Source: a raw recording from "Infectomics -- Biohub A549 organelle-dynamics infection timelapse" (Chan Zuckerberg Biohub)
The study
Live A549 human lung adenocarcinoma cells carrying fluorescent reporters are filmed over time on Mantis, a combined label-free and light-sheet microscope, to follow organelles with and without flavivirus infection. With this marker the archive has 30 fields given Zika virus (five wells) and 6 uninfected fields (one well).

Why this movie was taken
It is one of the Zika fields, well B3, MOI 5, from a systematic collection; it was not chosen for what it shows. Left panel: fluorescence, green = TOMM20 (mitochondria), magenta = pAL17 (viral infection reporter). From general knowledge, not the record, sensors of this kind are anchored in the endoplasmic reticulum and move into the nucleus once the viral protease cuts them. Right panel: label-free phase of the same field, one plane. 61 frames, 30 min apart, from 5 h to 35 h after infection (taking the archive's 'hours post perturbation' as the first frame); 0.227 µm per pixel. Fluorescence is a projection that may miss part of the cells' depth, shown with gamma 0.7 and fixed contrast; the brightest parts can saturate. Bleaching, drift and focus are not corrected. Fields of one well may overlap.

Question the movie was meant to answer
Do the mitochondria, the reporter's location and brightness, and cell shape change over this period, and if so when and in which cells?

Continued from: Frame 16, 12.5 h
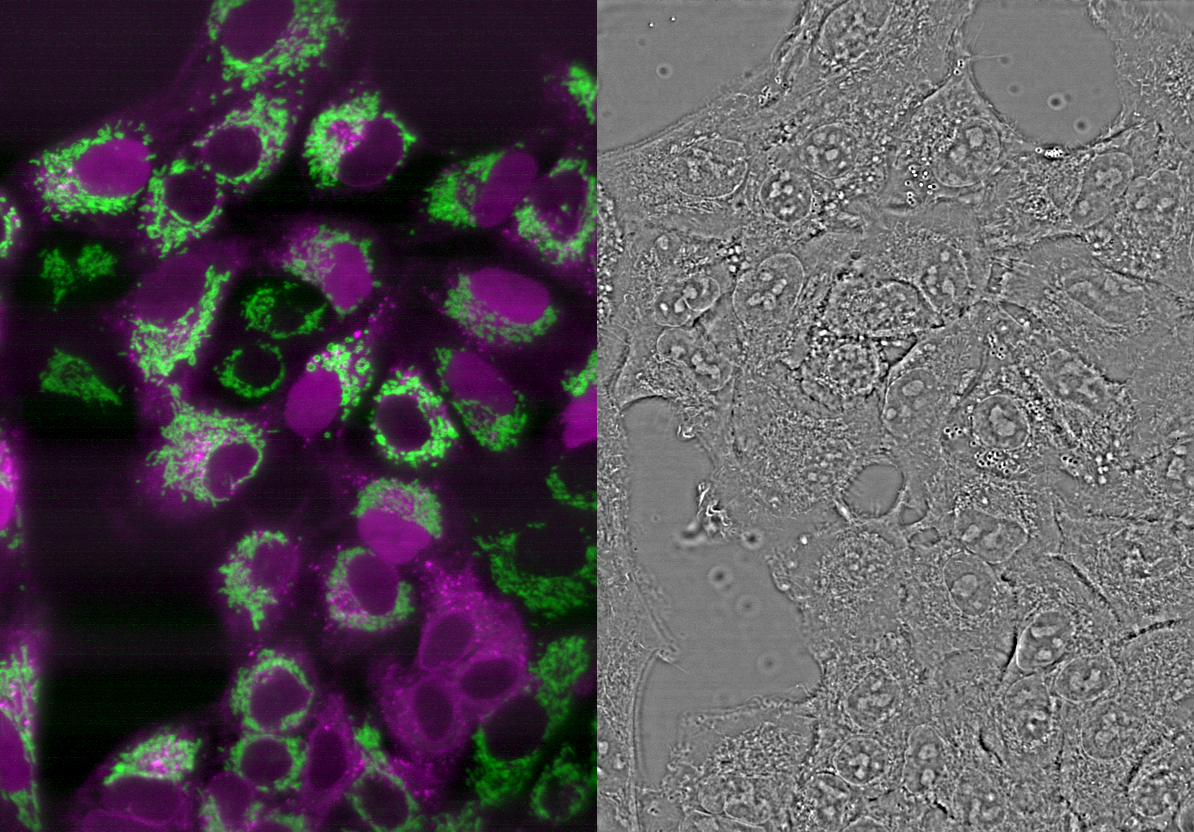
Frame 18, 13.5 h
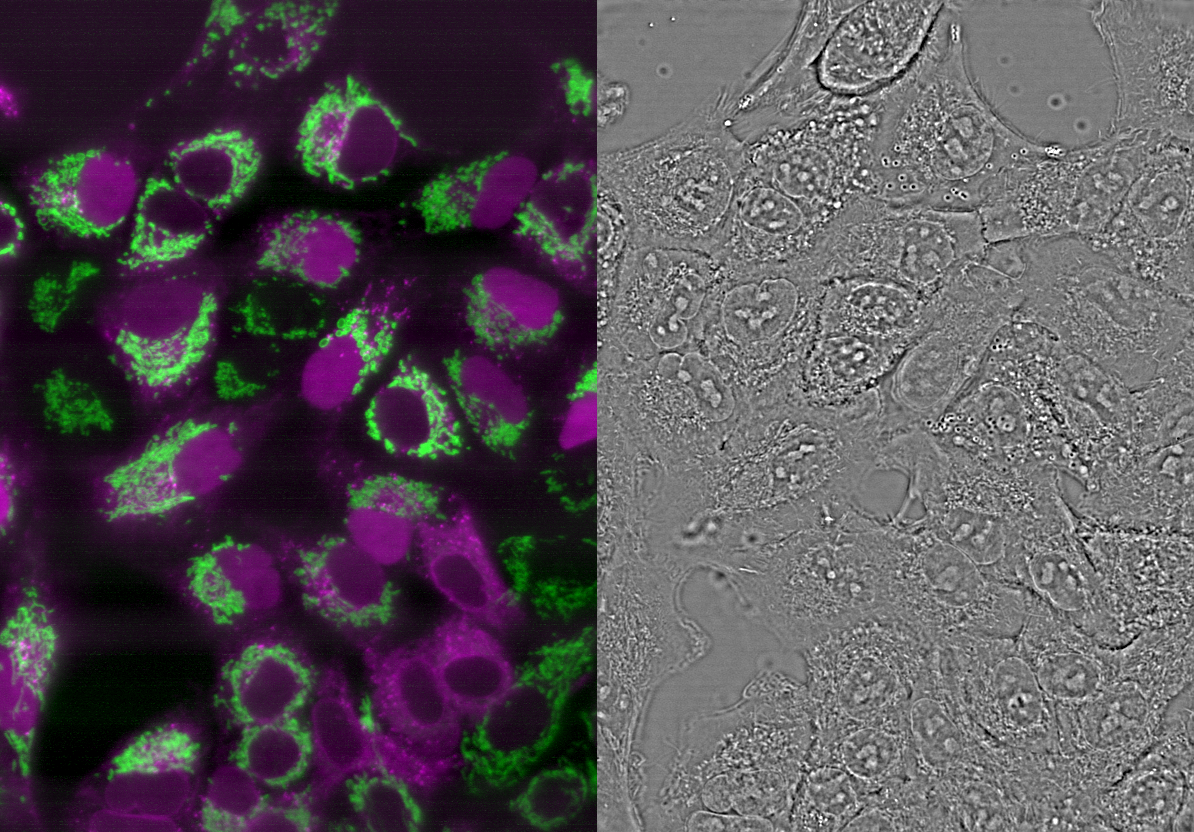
Nuclear reporter is now clearly separated in a subset of cells. Several upper and central nuclei have reached about twice the pAL17 level of their own mitochondria-rich cytoplasm, whereas in uninfected fields at this time the typical nucleus holds about 0.6 of its cytoplasm. Ongoing cleavage is the best explanation. The crowded lower group and the vacuolated cell remain below 1, so the response differs from cell to cell.

The two pAL17-positive daughters beside the gap are refilling their nuclei, from 0.6-0.9 at 12.5 h to 1.4-1.6 by 13.5 h, as they flatten and gather mitochondria on one side. Their parent already had a strongly labelled nucleus, so this is probably re-import of a soluble, already cut pool rather than new cleavage. One daughter's nucleus is no longer smooth: by 13.0 h it has scalloped lobes, within an hour of reforming, which suggests abnormal nuclear reassembly or early mechanical deformation.

The pAL17-positive cell at the upper free edge is probably entering mitosis. Its nucleus is still distinct at 13.0 h; 30 min later the cell has thickened and contracted, nuclear pAL17 has fallen, and short, scattered mitochondria invade its space. The gap shrinks as bordering cells spread into it.

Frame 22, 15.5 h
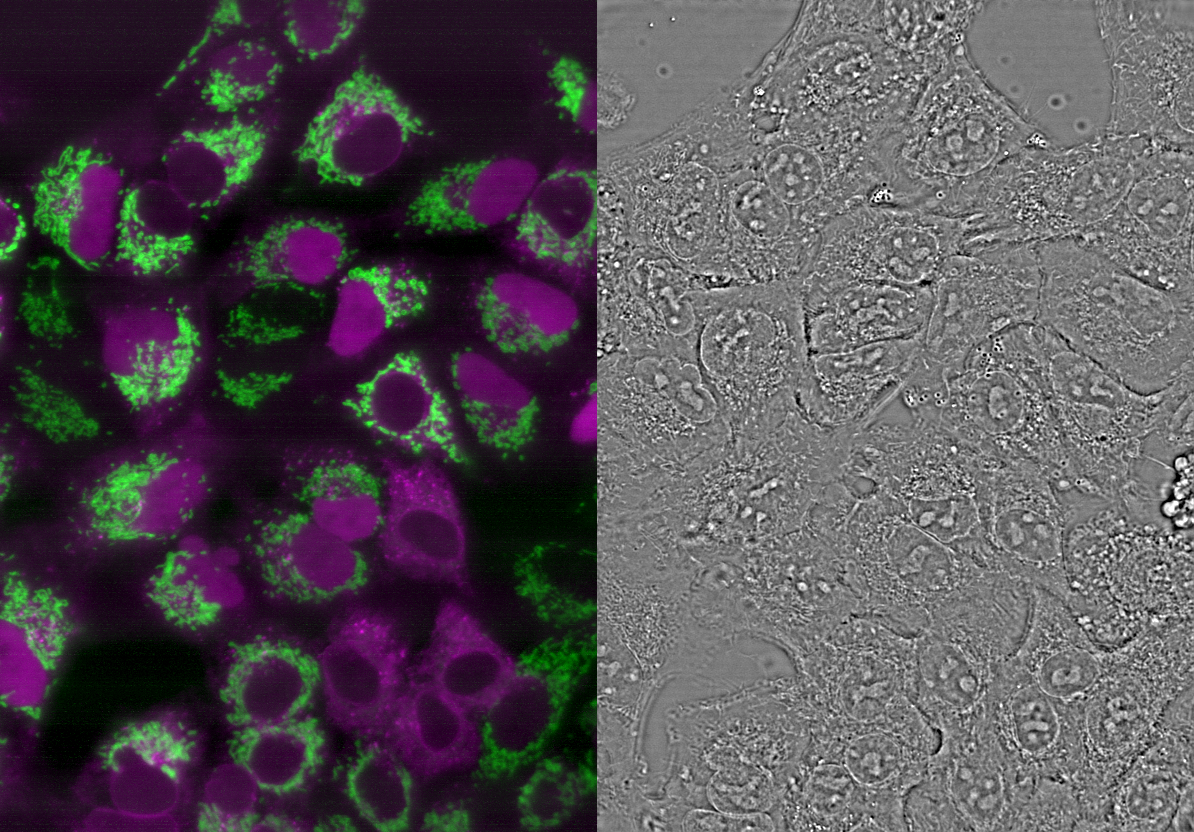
The pAL17-positive cell at the upper free edge did divide. Phase shows two separating daughters by 14.0 h, which flatten over the next hour. By 15.5 h TOMM20-marked mitochondria surround each nucleus, and the tracked nucleus is slightly brighter than its cytoplasm (about 1.3, from 1.15 at 14.0 h), so these daughters refill too, but slowly. The small central gap has nearly closed.

The nuclear shift deepens in the affected subset: one central pair member goes from about 1.0 to 1.7 since 13.5 h, and the cell above the formerly tapered one to nearly 4 as its cytoplasm empties. Lower-group nuclei stay darker than their cytoplasm, so cleavage looks advanced in some cells and undetected in others.

In the formerly tapered cell, rings regather beside the strongly pAL17-labelled nucleus, which goes from oval to angular by 15.5 h, probably under pressure from neighbours or cytoskeletal pulling. The daughter nucleus that reformed lobed after the 12.0 h division now carries more rounded lobes at its margin. Zika infection can yield multilobed nuclei through faulty mitosis in neural progenitors (PMC9093132), but lobing alone is not specific.

A cluster of refractile blebs appears at the sheet's right margin at 15.5 h. A dying cell is likely, though drifting debris is possible, and it has no obvious reporter signal.

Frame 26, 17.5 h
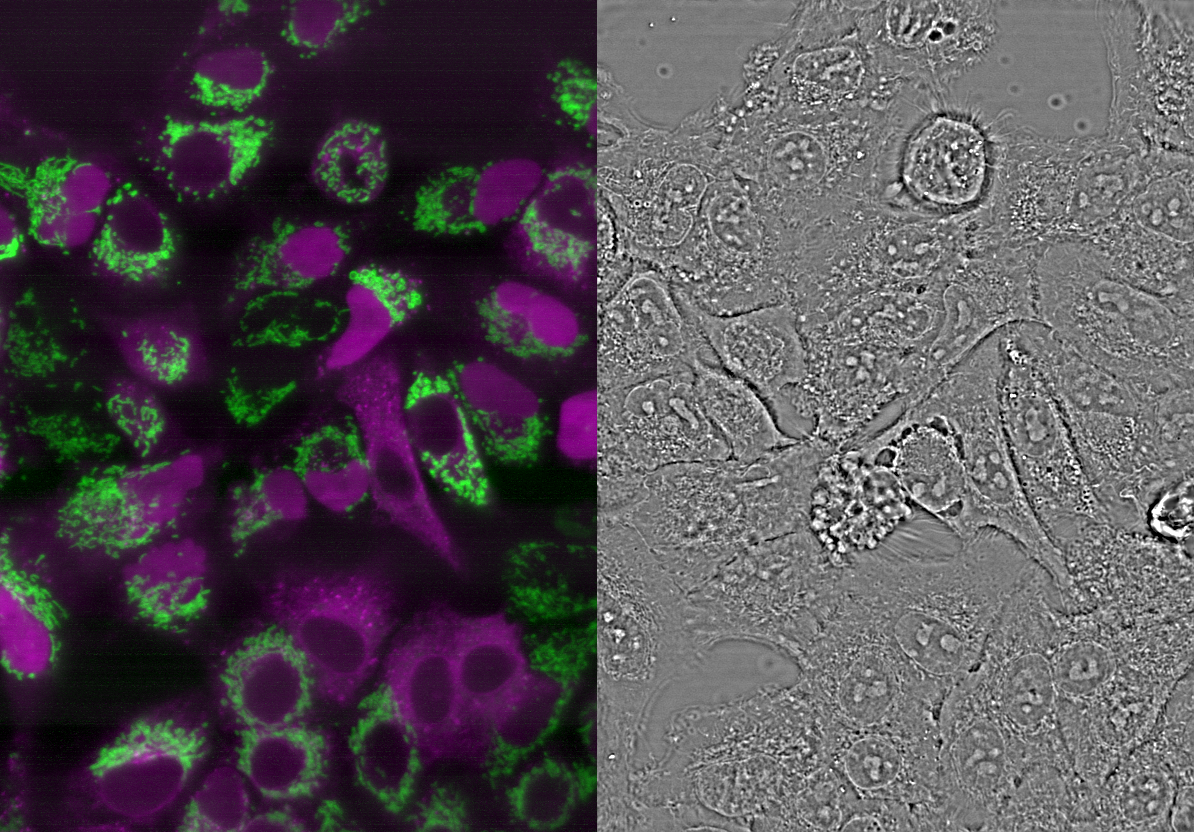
One pAL17-positive cell in the centre is probably dying, and it goes fast. At 17.0 h it is flat beside its partner; by 17.5 h phase shows it contracted and covered in blebs, with a much smaller nucleus and mitochondria pulled into a compact patch. Apoptosis-like actomyosin contraction would explain this. Its reporter had already moved: the nuclear-to-cytoplasmic ratio rises to about 2.0 by 17.0 h, from 1.7 at 15.5 h and below 1 early on. Death following protease activity therefore fits, although the cause is not shown. The adjoining cell, also reporter-filled, stays attached.

Division continues nearby. A cell with reporter-filled nucleus contracts at 16.5 h as pAL17 mixes into the cytoplasm, rounds up by 17.0 h, and leaves two daughters by 17.5 h. A cell near the upper edge rounds up at 17.0 h, its mitochondria scattered around a dark centre that probably holds chromosomes.

Two neighbours of the dying cell elongate from 17.0 h, before its blebbing, so they are not simply filling its space. The ring-mitochondria cell's nucleus is drawn into a taper, probably by cytoskeletal pulling. The lobed post-mitotic nucleus becomes smoother for now, so its shape is partly changeable. Lower-group nuclei stay darker than cytoplasm.

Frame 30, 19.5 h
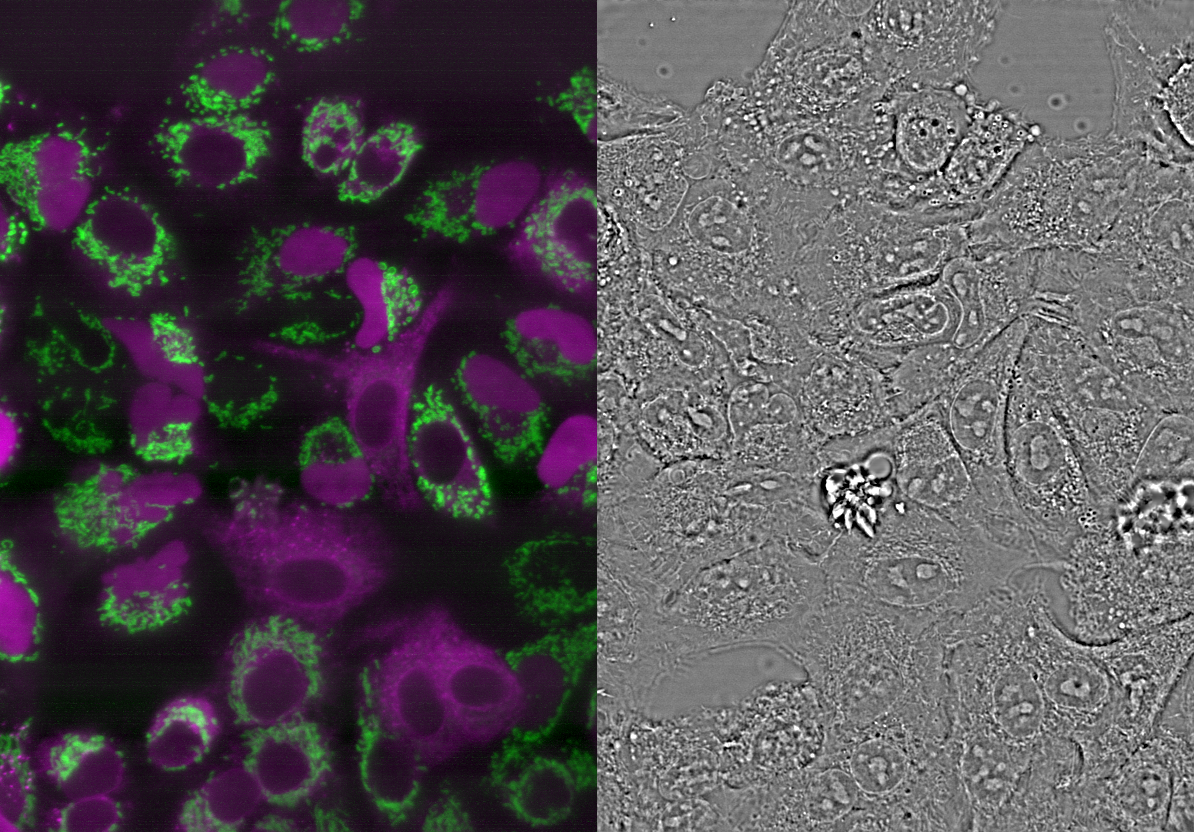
The apoptosis-like cell has now died. By 18.0 h it loses its concentrated nuclear pAL17 and most TOMM20 signal, probably as its nuclear and outer membranes fail, and by 19.5 h only a shrunken, refractile remnant is left.

Division continues. The rounded upper cell lingers in mitosis until 18.5 h, blebs strongly at 19.0 h, and leaves two daughters by 19.5 h, so blebbing alone does not identify death here. A lower-left cell holds a pAL17 concentration beside its nucleus, within the mitochondrial cap, by 18.0 h. It rounds up at 18.5 h and gives two daughters by 19.0 h. Reorganised ER could explain that focus, but it is not specific to infection. The earlier pair refills with reporter, one nucleus between 17.5 and 18.0 h, supporting rapid post-mitotic re-import.

The ring-mitochondria cell's nucleus now curves around its mitochondrial clump. Crowding or cytoskeletal pulling could bend it; a viral replication compartment remains speculative. Cells with reporter-poor nuclei show no general nuclear rise.

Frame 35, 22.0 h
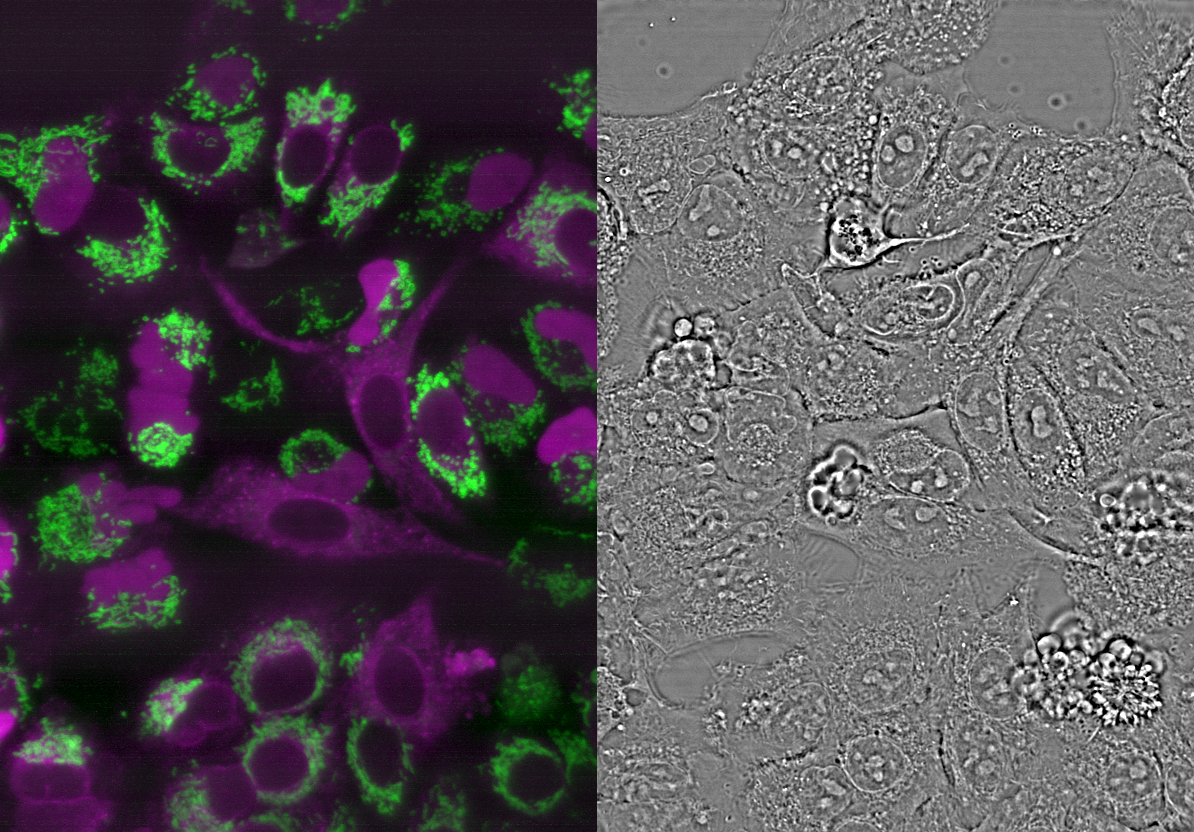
Death is becoming more frequent. The pAL17-positive cell above the curved-nucleus cell, whose reporter had been almost wholly nuclear for hours, is flat at 20.0 h. By 20.5 h it is a blebbed mass that has lost its nuclear reporter and most TOMM20 signal, leaving a shrunken remnant. In the lower group, one neighbour blebs by 21.0 h. Between 21.5 and 22.0 h a strongly labelled cell follows, its pAL17 collapsing into bright lumps; its nucleus was still reporter-poor, so death does not require visible translocation here. An almost reporter-free cell on the left starts blebbing by 22.0 h as its mitochondria contract.

Abrupt contraction suggests apoptosis. Uninfected fields filmed the same way show no such wave at this time, which favours Zika cytopathic effect over light damage, although they come from one well.

The vacuolated cell, reporter-poor in its nucleus since early on, now starts to shift: its nuclear pAL17 nearly doubles and the ratio rises from about 0.6 at 20.0 h to 1.0 at 22.0 h, without a division. Late cleavage is likely.

Near the first remnant, mitochondria ring a rounded zone pressing on a displaced, reporter-filled nucleus, possibly an ER-derived replication compartment; in A549 cells Zika replication vesicles cluster on one side of the nucleus (PMC13288479). Central reporter-rich cells become spindle-shaped with dark nuclei, while the upper daughters re-spread normally.

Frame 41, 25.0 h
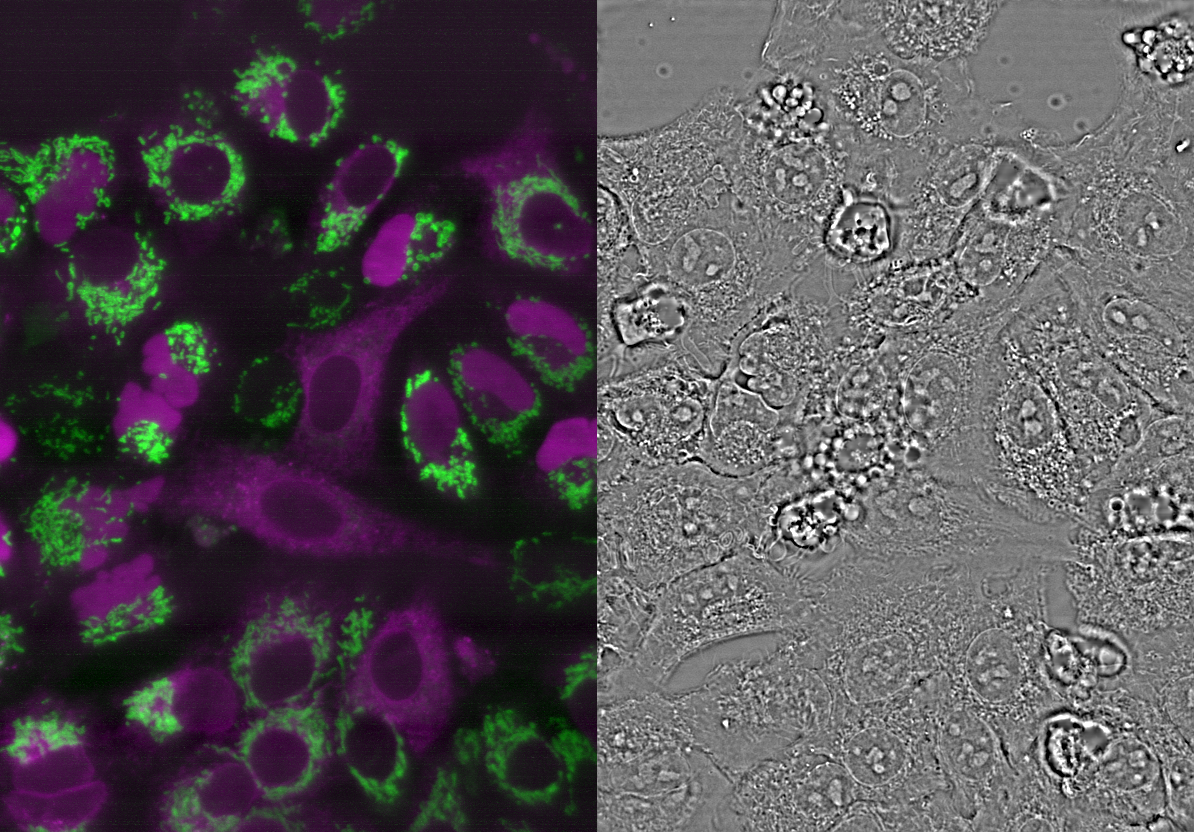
Death is spreading through the sheet, with four more cells lost, each within about one 30 min step. A pAL17-positive cell on the upper right blebs by 22.5 h, the cell with the mitochondria-ringed zone by 23.5 h, a right-edge cell by 24.0 h and a pAL17-positive cell at the upper edge by 24.5 h. All but the right-edge cell, which cannot be judged, carried reporter-filled nuclei for hours beforehand. Nuclear reporter and organised TOMM20 signal then vanish together, suggesting apoptosis-like contraction followed by membrane failure. Uninfected fields at this time show no comparable losses, so Zika cytopathic effect is the likelier cause.

The vacuolated cell completes the clearest translocation so far. From 22.0 to 24.5 h its nuclear-to-cytoplasmic ratio goes from about 1.0 to 2.0, its nuclear signal rising by half despite general fading, while its mitochondria stay thick and rounded around the nucleus. Cleavage can therefore begin late, in a cell already stressed.

The left cell completes its collapse: its mitochondria shrink to a compact patch by 22.5 h and fade.

The central spindle-shaped cell retracts its process and spreads by 23.5 h as its ringed neighbour dies, perhaps using the freed space; its nucleus stays dark. The curved nucleus becomes oval by 23.0 h, so its bend was reversible, favouring mechanical deformation over a stable replication compartment. Surviving networks mostly remain intact.

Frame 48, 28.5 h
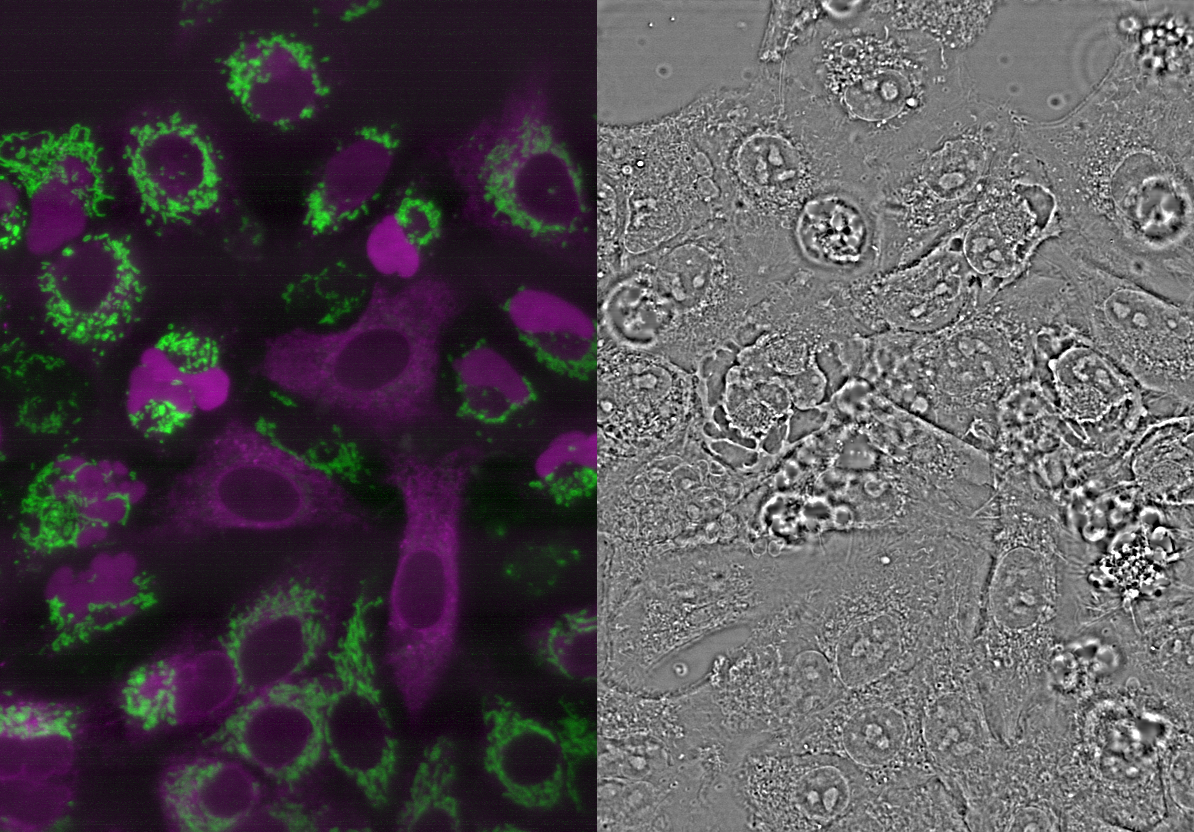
Two more cells die while their neighbours spread. A reporter-poor right-edge cell blebs by 26.0 h. The long-vacuolated cell, whose reporter had moved into the nucleus over the preceding hours, is still flat at 26.0 h, but by 26.5 h it contracts, blebs and loses its nuclear signal. Here nuclear translocation clearly preceded death, by a few hours. From 27.0 h a lower pAL17-rich cell extends toward this site, the central one broadens, and a reporter-poor cell shifts between them as its mitochondrial ring stretches out. Space freed by dying cells could prompt this.

The two upper daughters, dark-nucleated since they divided near 19.5 h, now begin to shift as well: from 25.0 to 28.5 h one goes from a nuclear-to-cytoplasmic ratio of about 0.65 to 1.9, its sister from 0.7 to 1.2. New cleavage, long after mitosis, is the likely cause.

Several reporter-filled nuclei on the left are lobed. The structure between two mitochondrial caps is really two nuclei, the sisters of the 17.5 h division, each dented by its own cap; they draw together by 27.0 h and overlap. Two others descend from the 12.0 h division. Faulty mitosis is thus one candidate, pressure from perinuclear viral membranes another. Higher up, mitochondria close into a ring around a pale zone beside a shrinking, reporter-filled nucleus. Other cells with cytoplasmic reporter keep smooth, dark nuclei, so cleavage there remains undetected.

